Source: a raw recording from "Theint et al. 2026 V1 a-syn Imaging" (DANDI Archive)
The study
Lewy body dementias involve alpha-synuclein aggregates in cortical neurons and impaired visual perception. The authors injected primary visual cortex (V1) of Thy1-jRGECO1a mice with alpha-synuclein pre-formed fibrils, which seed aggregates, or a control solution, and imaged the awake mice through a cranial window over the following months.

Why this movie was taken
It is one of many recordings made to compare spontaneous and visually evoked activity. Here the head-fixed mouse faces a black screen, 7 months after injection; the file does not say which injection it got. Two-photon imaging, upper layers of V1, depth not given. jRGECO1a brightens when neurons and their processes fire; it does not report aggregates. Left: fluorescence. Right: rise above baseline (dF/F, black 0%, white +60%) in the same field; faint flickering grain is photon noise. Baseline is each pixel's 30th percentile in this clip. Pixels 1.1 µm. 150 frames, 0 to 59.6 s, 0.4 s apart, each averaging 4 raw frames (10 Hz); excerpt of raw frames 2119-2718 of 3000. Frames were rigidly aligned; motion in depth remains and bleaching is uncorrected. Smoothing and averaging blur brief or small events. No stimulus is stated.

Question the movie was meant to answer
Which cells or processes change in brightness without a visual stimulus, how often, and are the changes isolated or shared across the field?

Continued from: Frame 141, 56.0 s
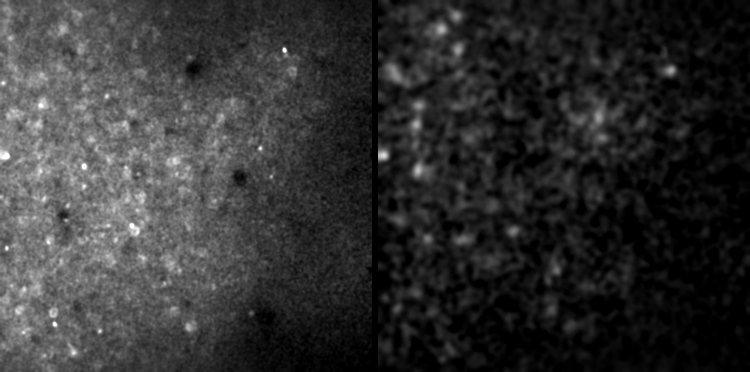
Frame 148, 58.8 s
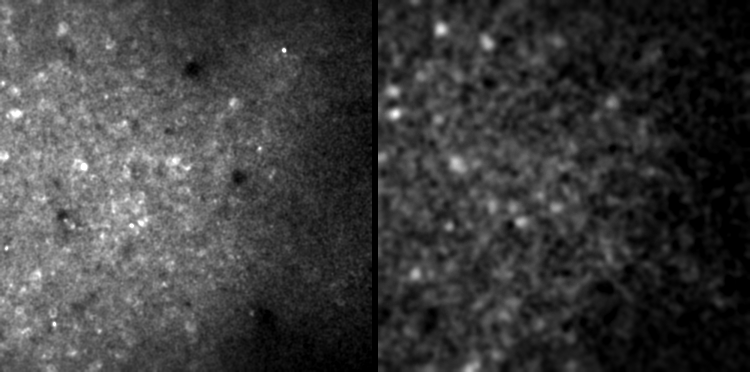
Several neurons or processes fire in short repeated bouts, then the neuropil makes its largest rise of the recording. Two structures on the brighter side, about 40 µm apart, are strong at 56.4 s, slightly weaker at 56.8 s, strong again at 57.2 s and faint by 58.4 s. Their dips and recoveries coincide, which suggests common input. A structure beside the central puncta, absent at 56.8 s, is intense at 57.6 s, weaker at 58.0 s and lost at 58.4 s, as a single burst followed by calcium clearance would be.

The neuropil is near baseline at 58.4 s, when one cell-sized structure near the field's edge is already active. By 58.8 s that structure is stronger, a neighbour has joined it and neuropil is raised by about 12% on the brighter side and about 7% on the dimmer one. Shared synaptic drive, with few cells strongly recruited, fits this. Movement does not: the isolated punctum stays in place and keeps its brightness. The dark spot beside the central puncta lies on a bright punctum whose fluorescence barely changes while its surroundings brighten. It probably holds sensor that no longer responds to calcium, as lysosomal jRGECO1a does.

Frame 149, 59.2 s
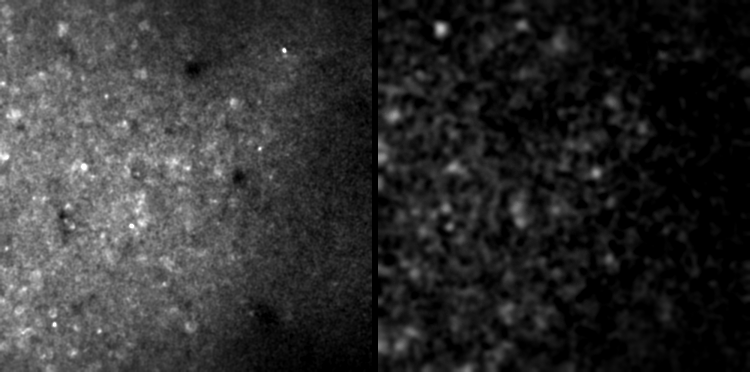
The broad rise of 58.8 s fades within 0.4 s, leaving a few structures active. The neuropil falls to about 5% above baseline on the brighter side and to near baseline on the dimmer one and between the upper and central vessels. Even allowing for a resting level below baseline, this is no faster than calcium clearance in this mouse line, where signals halve in about 0.11 to 0.18 s [PMC6181368], so the end of a shared synaptic drive explains it. The isolated punctum keeps its brightness and position and no vessel shows a clear change of size, so tissue moving in depth is not needed.

Individual structures diverge. One cell-sized structure near the upper edge stays strong, which means that it is probably still firing. Its bright neighbour falls to a third, an ordinary decay after a burst. Of another pair at the side margin, one member loses more than half and the other keeps somewhat more. A small spot near the central vessel, already raised at 58.8 s, still stands out weakly. Structures that were strong at 58.8 s keep a median of about two thirds of their signal, more than the neuropil does, so some continue firing as the shared input ends.

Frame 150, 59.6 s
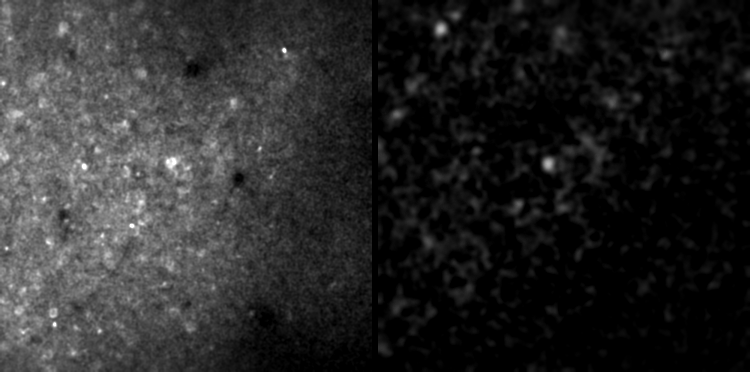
The neuropil sinks further, to or slightly below baseline across most of the field, while two compact structures remain strongly active. The cell-sized structure near the upper edge holds its signal in place. It has now stayed raised for more than 0.8 s, through the broad rise and its end. The sensor would lose most of its signal in that time, so sustained firing is the best reading.

One of the central bright pair, not raised at 59.2 s, becomes strong within 0.4 s. It rose at 8.8 s too, and the brightest puncta and resting outlines are steady, so a burst of spikes is more likely than a return to focus. A ring-like outline near the lower corner shows little dF/F rise and is probably a resting soma. The small spot near the central vessel has faded.

Overall, this minute's activity has two layers. Individual structures fire sparsely, with staggered timing and often repeatedly in place. Over them, the neuropil rises and falls across the whole field within about a second. Apart from the shift at 23.6 s and a small one at 51.2 s, the tissue held its depth, so most of these swings are probably real shared activity, though what drove them was not recorded.

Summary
Pyramidal neurons in V1 keep firing without a visual stimulus because recurrent, long-range and arousal-related inputs still reach them. Spikes admit calcium, and jRGECO1a brightens within somata and processes, then fades quickly: in this mouse line signals halve in about 0.11 to 0.18 s [PMC6181368]. In this minute, activity passed between small sets of structures, and several sites fired repeatedly in place: one beside a vessel from 30.8 to 34.4 s, at 36.8 to 38.8 s and at 51.6 to 53.6 s, and a pair that dipped and recovered together from 56.4 to 57.6 s. Over this, the neuropil rose by 5 to 12% across the field, for example at 8.8, 19.2, 34.0, 40.8, 51.6, 53.2 and 58.8 s, and fell very quiet at 18.4, 40.4, 42.4, 47.2 and 54.8 s. These swings decayed no faster than calcium clearance, and the brightest puncta barely changed during them, so they are probably shared synaptic activity rather than moving tissue or changing illumination. The tissue clearly changed depth once, between 23.2 and 23.6 s, when the steady puncta dimmed, one by half, and it shifted slightly again from 51.2 s. At 59.6 s two compact structures were strongly active above quiet neuropil.

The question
The movie largely answers this. Compact structures, some ring-like and probably somata, and diffuse neuropil all change without a visual stimulus. At any moment a median of about 13 structures stand more than 12% above their surroundings, and usually one to four exceed 25%; none do in the deepest lulls and about 30 do, at the lower threshold, in the busiest frames. Changes are both isolated and shared. Individual structures are mostly isolated: different ones lead within a second or so, and once the local neuropil is removed their traces are almost uncorrelated at any distance. The neuropil is shared: both sides of the field rise and fall together, several times in ten seconds, with almost no memory beyond about 0.8 s. Comparable swings occur in recordings from two other mice of the dataset that moved less. I cannot say what drives them, because running and pupil size are not given. I cannot give spike rates, because 0.4 s averaging merges bursts, and readings just after 23.2 s are compromised by the depth shift. The movie cannot address the effect of fibrils.

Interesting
First, some probable somata and processes stay active for one to three seconds while neighbours respond for one frame (20.4–23.6 s; 30.8–34.4 s; 51.6–53.6 s). Slow clearance is an unlikely cause, because other sites lose about 60% of their signal in 0.4 s. Repeated bursts are more likely, perhaps in particular cell types. I am fairly sure of the difference, less of its cause. Targeted electrophysiology with calcium imaging would test it.

Second, field-wide neuropil rises recruit few compact structures strongly (40.8 and 58.8 s), as if many cells receive input that pushes only a few to spike. Coherent neuropil with weak cell-to-cell correlation is known in mouse V1 [PMC5519560]. My confidence is moderate, since one plane samples few somata and out-of-focus light adds coherence. Pupil and running records, with a static second-colour label to follow depth, would help.

Third, several of the brightest puncta barely change while the neuropil swings around them, and one even appears as a dark spot in dF/F at 58.8 s. They may be lysosomes holding unresponsive sensor, which accumulates in these mice [PMC6181368]. I am fairly sure that they respond little, and unsure of their identity. Lysosomal staining in matched tissue, plus separate phospho-alpha-synuclein staining, could test whether they relate to either.

